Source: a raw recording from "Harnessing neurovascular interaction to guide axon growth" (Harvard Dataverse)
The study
The authors grow microvessels from human brain endothelial cells (hCMEC/D3, unlabelled) and GFP-labelled human brain vascular pericytes in a collagen/hyaluronan gel inside a microfluidic device, and test their barrier function. No neurons are described in this assay.

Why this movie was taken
It is one field of several from device 5, inferred to be a May 2017 pilot of the barrier assay, at about culture day 6; flow or static culture is unknown. 4-kDa FITC-dextran is perfused through the gel, outside the vessels (cells and dye inferred from the paper). No thrombin is recorded for this movie. Grey is a single 488 nm channel: GFP and dextran cannot be separated by colour. It is one confocal plane, unregistered, 1.24 µm/pixel, with fixed contrast (gamma 0.7). The 204 frames join several files across pauses: 1-12 = 0-5.5 min; 13-66 = 8.4-34.9; 67-127 = 40.2-70.1; 128-173 = 78.8-109.6; 174-204 = 111.6-132.8 with short pauses. Step 30 s, about 40 s from frame 128. Pump: unknown, then 1 µL/min from frame 67 and 3 µL/min from 128. Perfusion onset is unrecorded. View changes at frames 184-185 and scattered seams are artefacts; drift can move cells out of plane. The field need not contain a lumen.

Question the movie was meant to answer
How does fluorescence change over time in the gel, and in any cells or lumens in view, during dextran perfusion?

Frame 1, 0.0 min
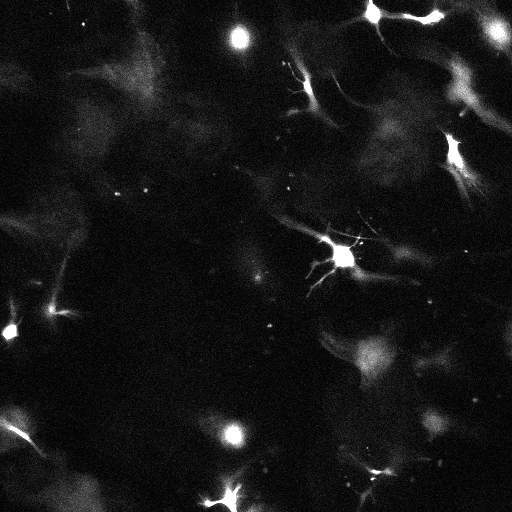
This gel is a simplified brain microvessel bed. Unlabelled endothelial cells can assemble into tubes whose tight junctions restrict passage between cells, while GFP-expressing pericytes spread through the collagen/hyaluronan matrix and, in brain capillaries, wrap the tubes and stabilise that barrier. The assay runs inside out: 4-kDa dextran, small enough to diffuse readily through a hydrated gel, is supplied outside the vessels. A tight lumen should stay dark as the matrix fills, and a leaky one should brighten; intact cells should also exclude the dye.

At this moment the matrix is nearly dark, so little dextran has probably reached this plane, and almost all the signal can be assigned to pericyte GFP. The pericytes are sparse and mostly solitary. Several extend long, branched processes from a compact body, as the cell near the centre does, and one beside it on the right ends in a frayed fan, probably where it grips collagen fibres. A few are round and process-free in this plane, which could mean rounding, poor spreading or an optical section that misses their arms. Hazy bodies are cells above or below focus. Small bright specks may be cell fragments or process tips.

No lumen can be identified: the endothelium is invisible here, and dark gel looks the same as an empty vessel until dye arrives.

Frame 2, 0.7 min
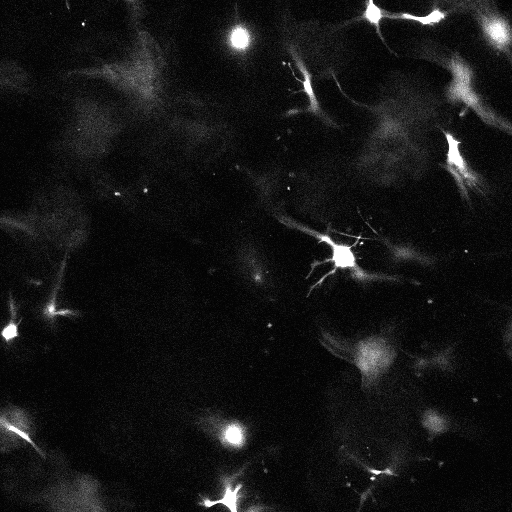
The system is effectively at rest over this half-minute. The gel between pericytes stays dark, with no gradient entering from any side; it even dims slightly and equally everywhere, as a small detector offset would do and arriving dye could not. So dextran has not reached this plane in detectable amounts. That is informative because a 4-kDa dextran typically diffuses on the order of 100 µm through a soft, hydrated gel in this time (3- to 4-kDa dextran moves at roughly 130-150 µm²/s in water [PMC3821608]), so a dye front already in the field should have visibly advanced. The broad haze between the upper pericytes keeps its place and strength, which fits GFP from cells out of focus better than spreading dye.

The pericytes hold their shapes: the central cell keeps its branches, and its neighbour's frayed fan stays splayed. Slight differences in the faintest process tips are no more than noise or a small focus shift would give. Such anchored processes usually remodel over many minutes to hours, so this stillness says little about cell health, and barrier function remains untested.

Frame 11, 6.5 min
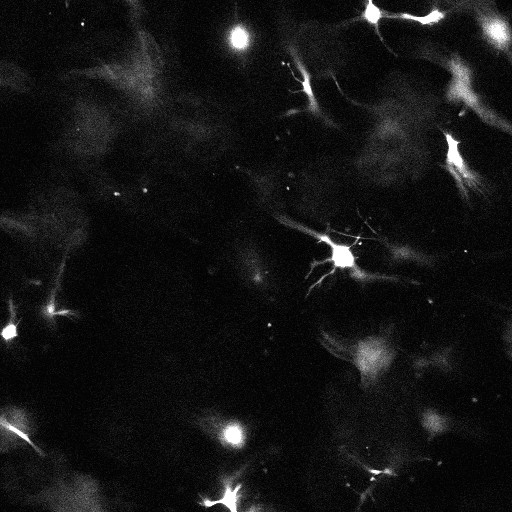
The matrix has still received no detectable dextran after several minutes, so the barrier has not yet been challenged. Over this interval a 4-kDa dextran would typically diffuse some 200 µm through a soft hydrated gel, yet the spaces between pericytes stay equally dark and no edge of the field brightens first. The likeliest reason is that perfusion has not started or the dye is still far away. A faint, even amount of dye below the display threshold cannot be excluded.

The haze between the upper pericytes neither spreads nor strengthens, which further supports out-of-focus GFP over a pool of dye.

The pericytes keep their anchorage. The central cell's arms and its neighbour's frayed fan neither retract nor extend, and the round cells neither spread nor visibly bleb. Small changes in the faint process near the left edge come and go, so they probably reflect focus rather than motility. This interval therefore serves mainly as a GFP baseline for judging later dye arrival.

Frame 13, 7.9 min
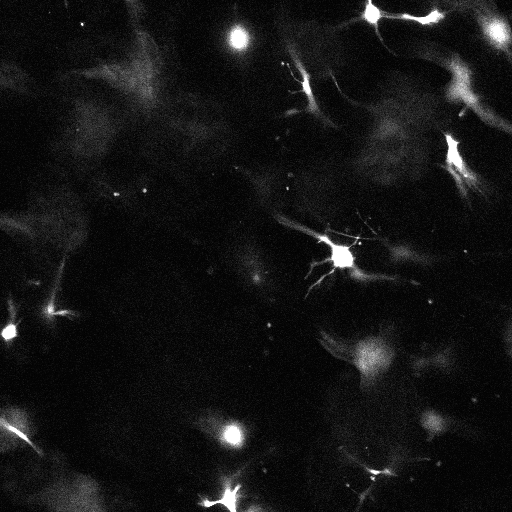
The gel still shows no dextran, so its pericytes and any unlabelled vessels remain unchallenged. The matrix between cells stays at its starting darkness and no front enters. The recording log puts a pause of nearly three minutes just before this frame, so the real interval is over three minutes, longer than the labels suggest. Dye already close by should have shown in that time, which favours perfusion not having started or dye still being far off.

The pericytes keep their branching, anchorage and position: across the pause the cells move by less than a micrometre. Only the faintest arms dim, by a few per cent, while the central cell's threads and side branches look the same. Light GFP bleaching or a slight focus change would do this, whereas active pericytes would extend or retract arms independently. Slow remodelling below this resolution cannot be excluded, and this still says nothing about barrier tightness.

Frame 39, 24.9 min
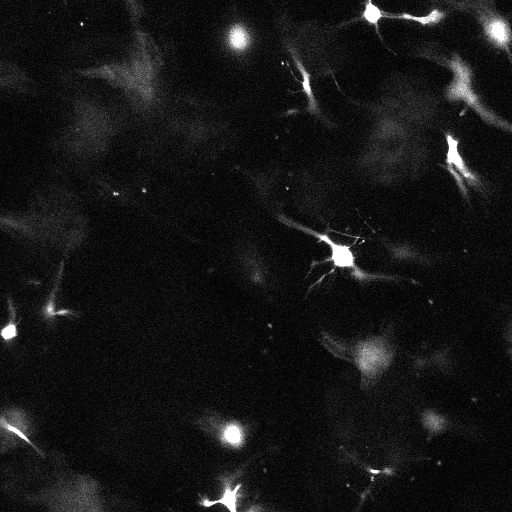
Dextran begins to reach the matrix during this interval, at very low concentration. For the first several minutes the gel stays at its baseline; from about 13-15 min by the log it starts to creep upward, and by the end the open area left of and below the central pericyte is nearly half again as bright as before. The right side rises about half as much. No edge or sharp front crosses, so the dye arrives as a shallow ramp, as expected of a small molecule smoothed by hundreds of micrometres of gel, probably from the left or from neighbouring depths. By the log this is 13 minutes, all under the early, unknown flow. No dark outline of a vessel or unlabelled cell resolves yet, so the barrier is barely challenged.

The pericytes hold their main arms and positions, as expected of spread cells anchored in collagen. Only fine structures change: the thin curved process beneath the upper cells gradually fades, and the fan of the right-hand cell looks less frayed, with clearer prongs. The upper slender cell loses about a sixth of its GFP signal while other cells lose less. Slow focal drift and some GFP bleaching probably contribute, so this dimming should not be read as retraction or cell damage.

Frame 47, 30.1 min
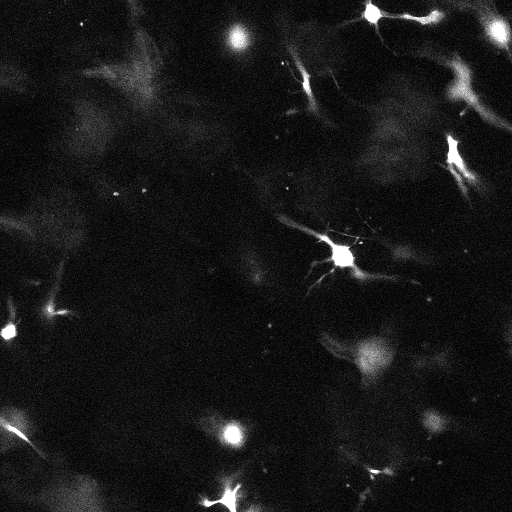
Dextran keeps entering the matrix, slowly and still at low concentration. Over these four minutes by the log the dye signal left of and below the central pericyte roughly doubles, while the right side gains about half as much. The rise is smooth and has no front, so it fits diffusion from the left or from neighbouring depths. No dark outline of a vessel or unlabelled cell yet resolves against the faint gel, so the barrier remains untested. The broad haze between the upper pericytes keeps its shape, as expected of GFP from cells out of focus.

The pericytes stay anchored: the central cell keeps its main arms, its neighbour's prongs remain splayed, and the round cells neither spread nor bleb. Only the finest structures differ. The bead on the central cell's thin branches shifts by a few micrometres, and a few isolated specks move slightly or dim. Minor remodelling of process tips could do this, but so could continuing focal drift. Stable bodies and thick arms argue against acute contraction or injury, while leaving slower changes unresolved.

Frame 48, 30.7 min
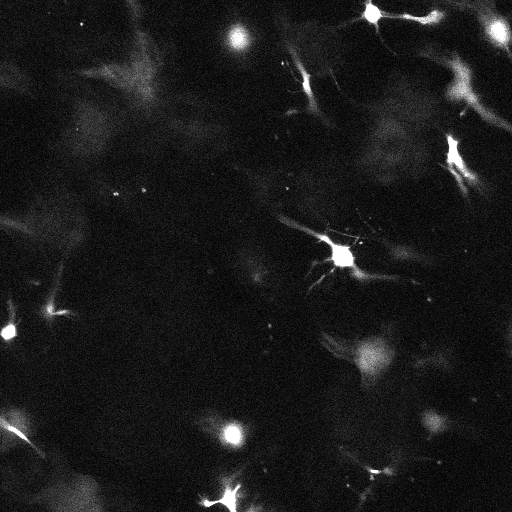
Dextran continues its slow entry into the matrix, but this half-minute adds almost nothing. The whole field lifts slightly and by nearly the same amount at once: gel on the left, gel on the right and the darkest areas together. Dye spreading through gel would raise the fuller side more and would not jump in 30 seconds after rising smoothly for minutes. A small detector offset explains the step, and a dye-free corner in another field of this device steps up at the same moment. The true dye level is therefore about what it was just before. No dark lumen or unlabelled cell stands out against the gel, leaving the barrier untested.

The pericytes do not respond visibly: the central cell keeps its main arms and the round cells keep their outlines. Its finest lower branches and a few neighbouring faint processes change slightly in sharpness, which fits a small focus shift better than retraction in half a minute.

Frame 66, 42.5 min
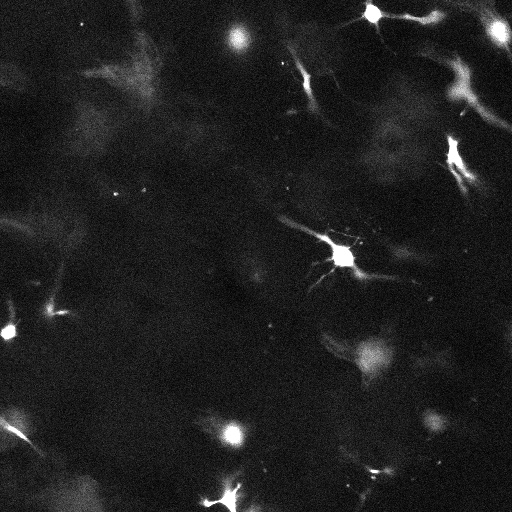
Dextran builds up steadily in the matrix and is now visible by eye. Its signal left of and below the central pericyte grows about two-and-a-half-fold over this interval, while the right side rises at about half that rate. No sharp front crosses. A shallow, lopsided rise suggests dye arriving from the left or from neighbouring depths and smoothed by diffusion; a uniform detector offset would not favour one region. By the log this is about 9 minutes, ending just before the recorded 1 µL/min pump setting, so the dye is arriving under the earlier, unknown flow.

Faint darker patches begin to show left of the central pericyte and further out near the V-shaped process. They could be unlabelled cells or a lumen excluding dextran, or just uneven filling, so barrier tightness is still unresolved.

The pericytes keep their bodies and main arms. The central cell's finest branches and the thin processes above it fade, probably from continuing focal drift or bleaching, though slight remodelling is possible.

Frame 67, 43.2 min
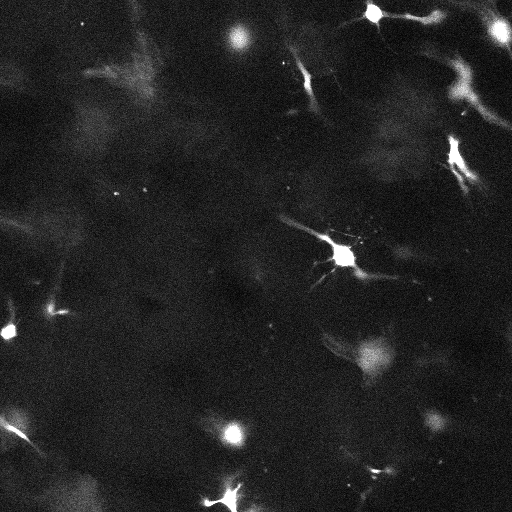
The matrix now holds clearly more dextran, and the clearest sign is what stays dark within it. The dye signal left of and below the central pericyte is over a third higher than before, and the darker patches noted earlier stand out better: an elongated one left of that cell, and a smaller one further left, near the V-shaped pericyte process. Something there is probably excluding dye. Unlabelled endothelial cells, a tight lumen or simply unevenly filled gel could all look like this, so the patches do not yet demonstrate a barrier.

The log puts a pause of about five minutes before this frame, the first at 1 µL/min. The rise is what the earlier pace would have delivered during that pause, so it cannot be credited to the new flow.

The pericytes keep their bodies, main arms and places, shifting together by only about a micrometre. Some fine prongs sharpen, which fits a small focus change after the pause better than active remodelling.

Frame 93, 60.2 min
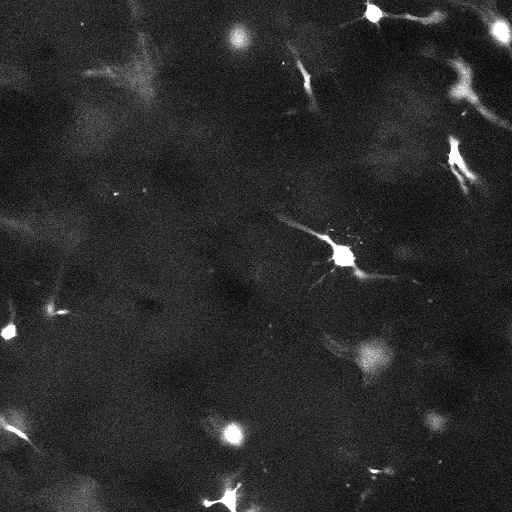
Dextran keeps accumulating slowly in the matrix, and dye exclusion is becoming the better reading of the dark patches. During this stretch, about 13 minutes by the log and all at the recorded 1 µL/min, the gel lightens gradually without a front, and also to the right of the central pericyte, though at only about half the rate seen on the left. The patches left of that cell and near the V-shaped process lag behind and sharpen in place, and fainter ones emerge elsewhere. A detector offset would lift patches and gel equally, so this supports real dye entry.

Stationary patches could be unlabelled endothelial cells or dye-tight lumens slightly out of focus, although less permeable gel remains possible. None resolves into a continuous tube with a wall, so their darkness cannot yet be credited to tight junctions.

The pericytes keep their bodies and thick arms. The thin thread above the central cell now survives only as a row of beads, and its lower branches fade against the brighter gel, probably from bleaching or focal drift, though slight retraction or beading is possible.

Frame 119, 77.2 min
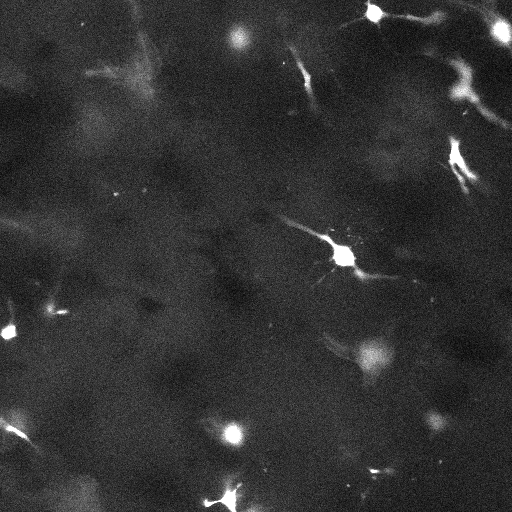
Dextran continues to build up slowly in the matrix while some structures keep excluding it. The gel lightens steadily, without a front or a jump, over about 13 minutes by the log, all at the recorded 1 µL/min. It stays dimmer toward the upper right, and dye probably still arrives mainly from the left or from other depths.

The dark patches stay put and hold about half the signal of the gel around them, so they become easier to see without becoming truly empty. Some signal in their cores may be blur from dyed gel above and below. The one near the V-shaped process is compact and about as large as a pericyte body, roughly 28 by 18 µm, which favours an intact unlabelled cell, probably endothelial. The elongated one beside the central pericyte shows a faint narrow extension, as a spread cell or short vessel segment might. No wall or continuous lumen resolves, so this exclusion could reflect cell membranes and does not show tight-junction sealing.

The pericytes keep their bodies and thick arms. The central cell's finest lower branches fade further into the brightening gel, so slight retraction cannot be separated from bleaching, focal drift or lost contrast.

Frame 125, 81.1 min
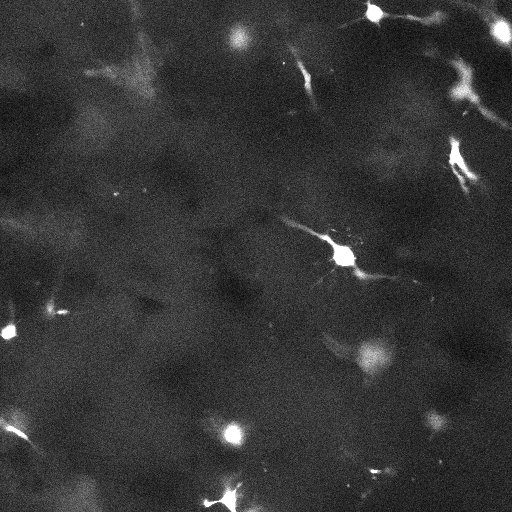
Dextran keeps entering the matrix at its previous slow pace. Over about three minutes by the log, all at the recorded 1 µL/min, the dye signal rises by roughly 6% once a small, uniform detector step at the end is set aside. That is small to the eye but steady, as a slow supply spreading through several hundred micrometres of gel would give. The upper right stays dimmer, so the gradient persists.

The excluding structures hold their places, outlines and contrast. The patch beside the central pericyte stays at about half the signal of its surroundings, and the one near the V-shaped process remains a compact wedge about as large as a pericyte body. A spread endothelial cell or the edge of a small vessel would suit either, and without a resolved wall the barrier is untested.

The pericytes keep their bodies and thick arms. The lower projection of the hazy cell below the central one softens slightly, as small focal drift would produce, so retraction need not be invoked.

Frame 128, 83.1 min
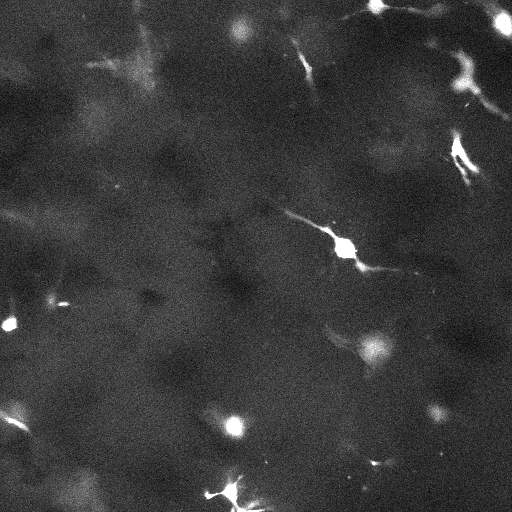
Dextran in the matrix rises clearly, by about a sixth, over what is really nearly ten minutes: the log puts a pause of nearly nine minutes just before this frame, the first at 3 µL/min. The gain matches the earlier pace, so supply evidently continued through the pause. The upper right remains dimmer. The faster flow has had no time to show an effect.

The excluding patches hold their share of darkness, at about half the signal of the gel. The one near the V-shaped process keeps its compact, wedge-like shape, which would suit an unlabelled cell but cannot identify one or show a lumen.

The pericytes keep their bodies and thick arms. They shift together by about 7 µm in a single step before the pause and slightly more across it. At that step the central cell's fine lower branches vanish and its beads fade, while its two thick arms sharpen. Loss at the very moment of the jump fits a change of focal plane better than coordinated retraction. The lowest pericyte's extra branches come into view with that shift; they need not be new growth.

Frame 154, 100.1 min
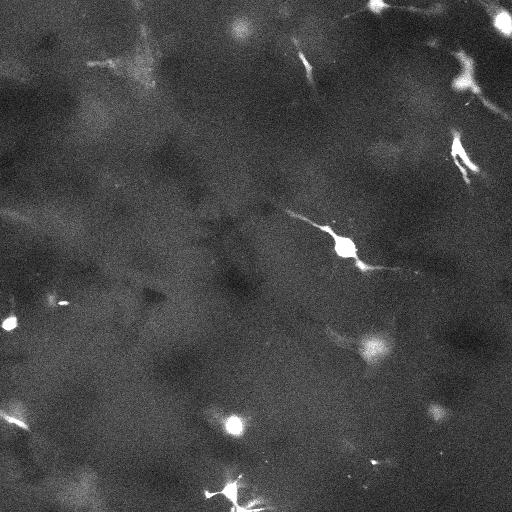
Dextran continues its slow build-up in the matrix, and the excluding structures keep pace well behind it. Over roughly 18 minutes by the log, all at the recorded 3 µL/min, the dye signal left of and below the central pericyte grows by about a third, without a front or a step. That is the same pace as under 1 µL/min, so the faster flow has no obvious effect here, perhaps because transport through the gel limits delivery. The upper right remains dimmer, so the gradient persists.

The patch near the V-shaped process stays a compact wedge and now shows a faint tail, and the one beside the central pericyte shows narrow extensions above it. Both remain at about half the signal of the gel. Such angular, branching shapes would suit spread unlabelled endothelial cells or a thin vessel segment, but no wall or lumen resolves, so tight-junction sealing remains untested.

The pericytes keep their bodies and thick arms. Faint arms of the V-shaped process and the hazy cell dim gradually, probably from bleaching or focal drift, which may also have brought the tail into view.

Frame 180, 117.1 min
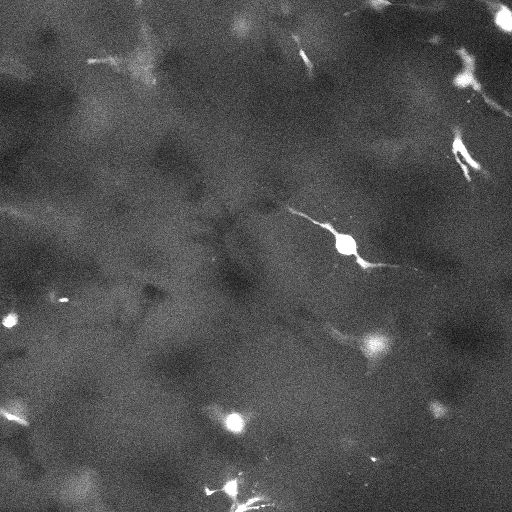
Dextran continues to accumulate slowly around structures that still exclude it. Over nearly 20 minutes by the log, including a pause of about two minutes, the dye signal grows by about a quarter, without a front. The dim gel between the central pericyte and the upper right rises by a similar fraction, so the gradient is carried upward rather than erased. No acceleration accompanies the 3 µL/min setting.

The patch beside the central pericyte stays dark with its narrow extensions, and a fainter dark streak becomes clearer toward the arm of the hazy pericyte below. Near the central pericyte's upper arm tip a small dark body and, above it, a faint ring about 15 µm across with a brighter centre now show. A rounded unlabelled cell or the cross-section of a narrow vessel could look like this, but a single plane cannot decide. The wedge near the V-shaped process keeps its shape and its tail becomes more distinct, as a cell body with a process would look.

The central pericyte keeps its body and thick arms. Cells shift together by a few micrometres while the uppermost pericyte and the slender one below it dim, consistent with drift rather than coordinated retraction.

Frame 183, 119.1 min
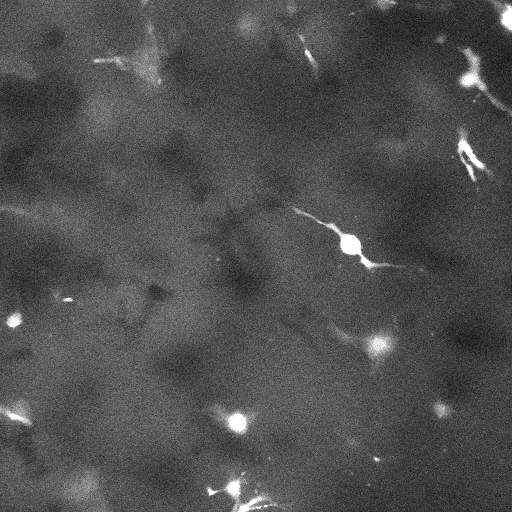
Dextran delivery is beginning to change. For the first minute or so the gel rises at its old slow pace, then in the last frame the left side gains about 4% at once while the right does not move. A detector offset would lift both sides, so this is probably more dye starting to arrive from the left, although cells and focus also shift here and one frame alone would be weak evidence. The upper right stays dimmer.

The excluding structures stay dark relative to the gel. The wedge near the V-shaped process keeps its thin tail, and the streak beside the hazy pericyte's arm sharpens. A dye-excluding cell body with slender processes would look like this, so a spread unlabelled endothelial cell gains some support, although a thin vessel segment remains possible. No continuous walled lumen resolves, leaving tight-junction sealing untested.

The pericytes shift together by about 5 µm. A faint upward projection appears on the hazy pericyte and a thread links the upper-right cell to its nearby speck, while the uppermost pericyte dims. Such simultaneous gains and losses fit a focal change better than new growth or retraction.

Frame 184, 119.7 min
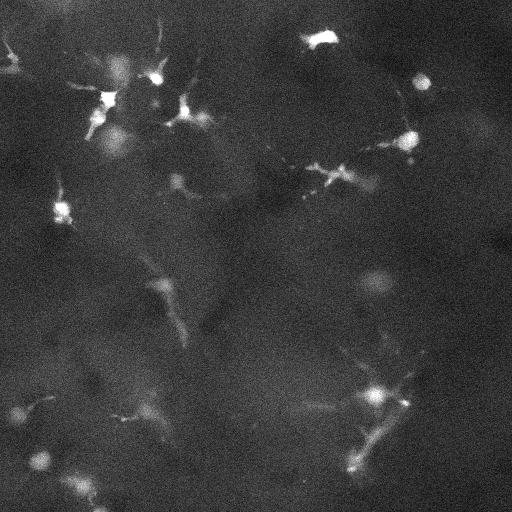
The recording now samples a different part of the gel, so the sudden replacement of every cell is a known view change, not migration or death. No response of the earlier pericytes or dye-excluding patches can be read from this step.

The pericytes here are more numerous, and several sit close together at the upper left. Some are round with few processes. Others extend branched arms, and broken rows of dots beside the branched cell at upper centre-right are probably thin processes weaving through the optical plane, although beading or fragmentation is possible. At the lower right, a body with fine radiating arms lies beside a long, thick process, as a pericyte gripping fibres or following an unseen vessel might.

The matrix is dimmer than in the previous view, which cannot mean dextran washed out in half a minute; this region probably holds less dye, or lies at another depth. A vague dark band runs from below the branched cell toward the elongated pericyte. It could be dye-excluding endothelium or unevenly filled gel, and without a baseline here the barrier remains untested.

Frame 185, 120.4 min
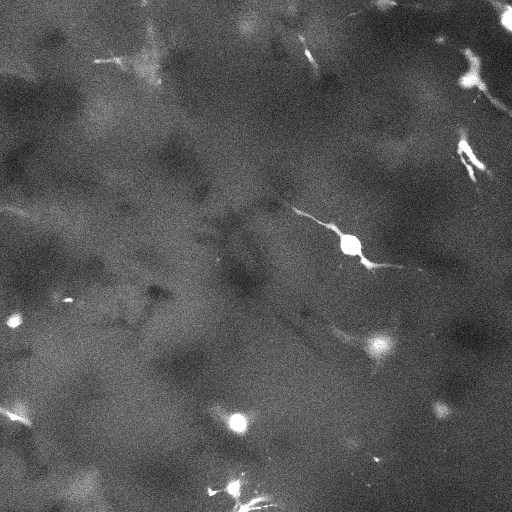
The recording is back on the original cells, and in the short absence dextran has started to arrive faster. The central pericyte with its two opposed arms, its pronged neighbour, the hazy cell below and the tailed wedge near the V-shaped process all sit where they were before the interruption. Compared with that earlier moment, about 80 seconds ago by the log, the gel on the left is about an eighth brighter, a gain that took five minutes or more at the old pace. The right side gains only a few per cent, so the extra dye seems to come from the left or from depths nearer the supply.

The excluding structures brighten less than the gel and so stand out. The wedge keeps its tail, a thin streak runs toward the hazy pericyte, and a branching streak ends in a small dark body near the central pericyte's upper arm tip, with a faint ring, brighter in its centre, just above. A rounded unlabelled cell or a narrow vessel in cross-section could form such a ring. No continuous walled lumen resolves, so the barrier remains untested.

The pericytes show no response to the faster delivery. The central cell's rounded body and opposed arms resemble the "bump-on-a-log" form known on capillaries [PMC8421025], though no vessel is visible beneath it.

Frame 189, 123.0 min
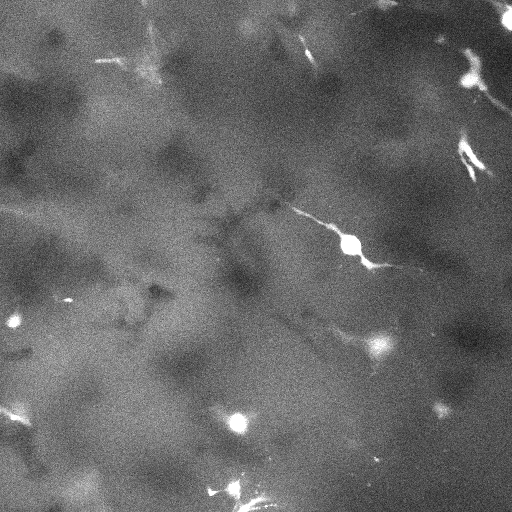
Dextran is now pouring into the gel much faster than before. Within about three minutes by the log the left side brightens by nearly half, a pace more than ten times that of the previous hour, while the right gains about a quarter and the upper right corner stays darkest. There is still no sharp front, but the left leads, so the new dye probably comes from that side or from neighbouring depths. A detector gain change would scale all regions at the same moment, so it is unlikely. Other fields of this device speed up at about the same time, which points to a change in supply reaching the whole gel rather than anything these cells did. The pump setting on record is still 3 µL/min.

The excluding structures brighten in proportion and keep about half the signal of the gel. The wedge near the V-shaped process shows its tail and a fainter side branch, much as a spread, unlabelled endothelial cell would look. The branching streak ends in a small dark body that stops roughly 10 µm short of the central pericyte's visible arm tip, so contact is not shown. No continuous walled lumen resolves, and tight-junction sealing remains untested.

The pericytes keep their bodies and main arms through this surge. The hazy cell's leftward arm changes slightly in sharpness, probably from focus.

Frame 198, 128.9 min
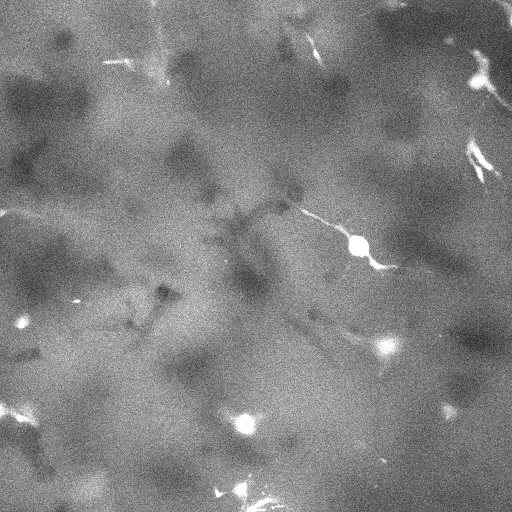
The surge of dextran spreads across the gel and then slows. Over about six minutes by the log the left side gains another fifth and is levelling off, while the right, which started later, rises by well over half. The left reached its half-way point at about 121 min and the right at about 124 min by the log, a lag of roughly three minutes across some 450 µm. Diffusion alone would usually take somewhat longer than that, so flow through the gel or supply from other depths probably helps. The upper right corner still lags.

The structures that exclude dye keep their relative darkness. Near the central pericyte's upper arm tip, the rounded body that looked like a ring is now a more evenly dark disc about 15 µm across, smaller than that pericyte's 25 µm body, beside the small one ending the branching streak. Its ring or disc look probably depends on focus. An intact unlabelled cell, probably endothelial, would suit it; a narrow vessel in cross-section is possible. The arm still stops about 10 µm short, so contact is unproven. The wedge near the V-shaped process also stays dark.

All cells shift together by about 9 µm as the central cell's faint far tip fades and the hazy pericyte's arm changes. Stage or focus drift, with a brighter background, explains this better than retraction.

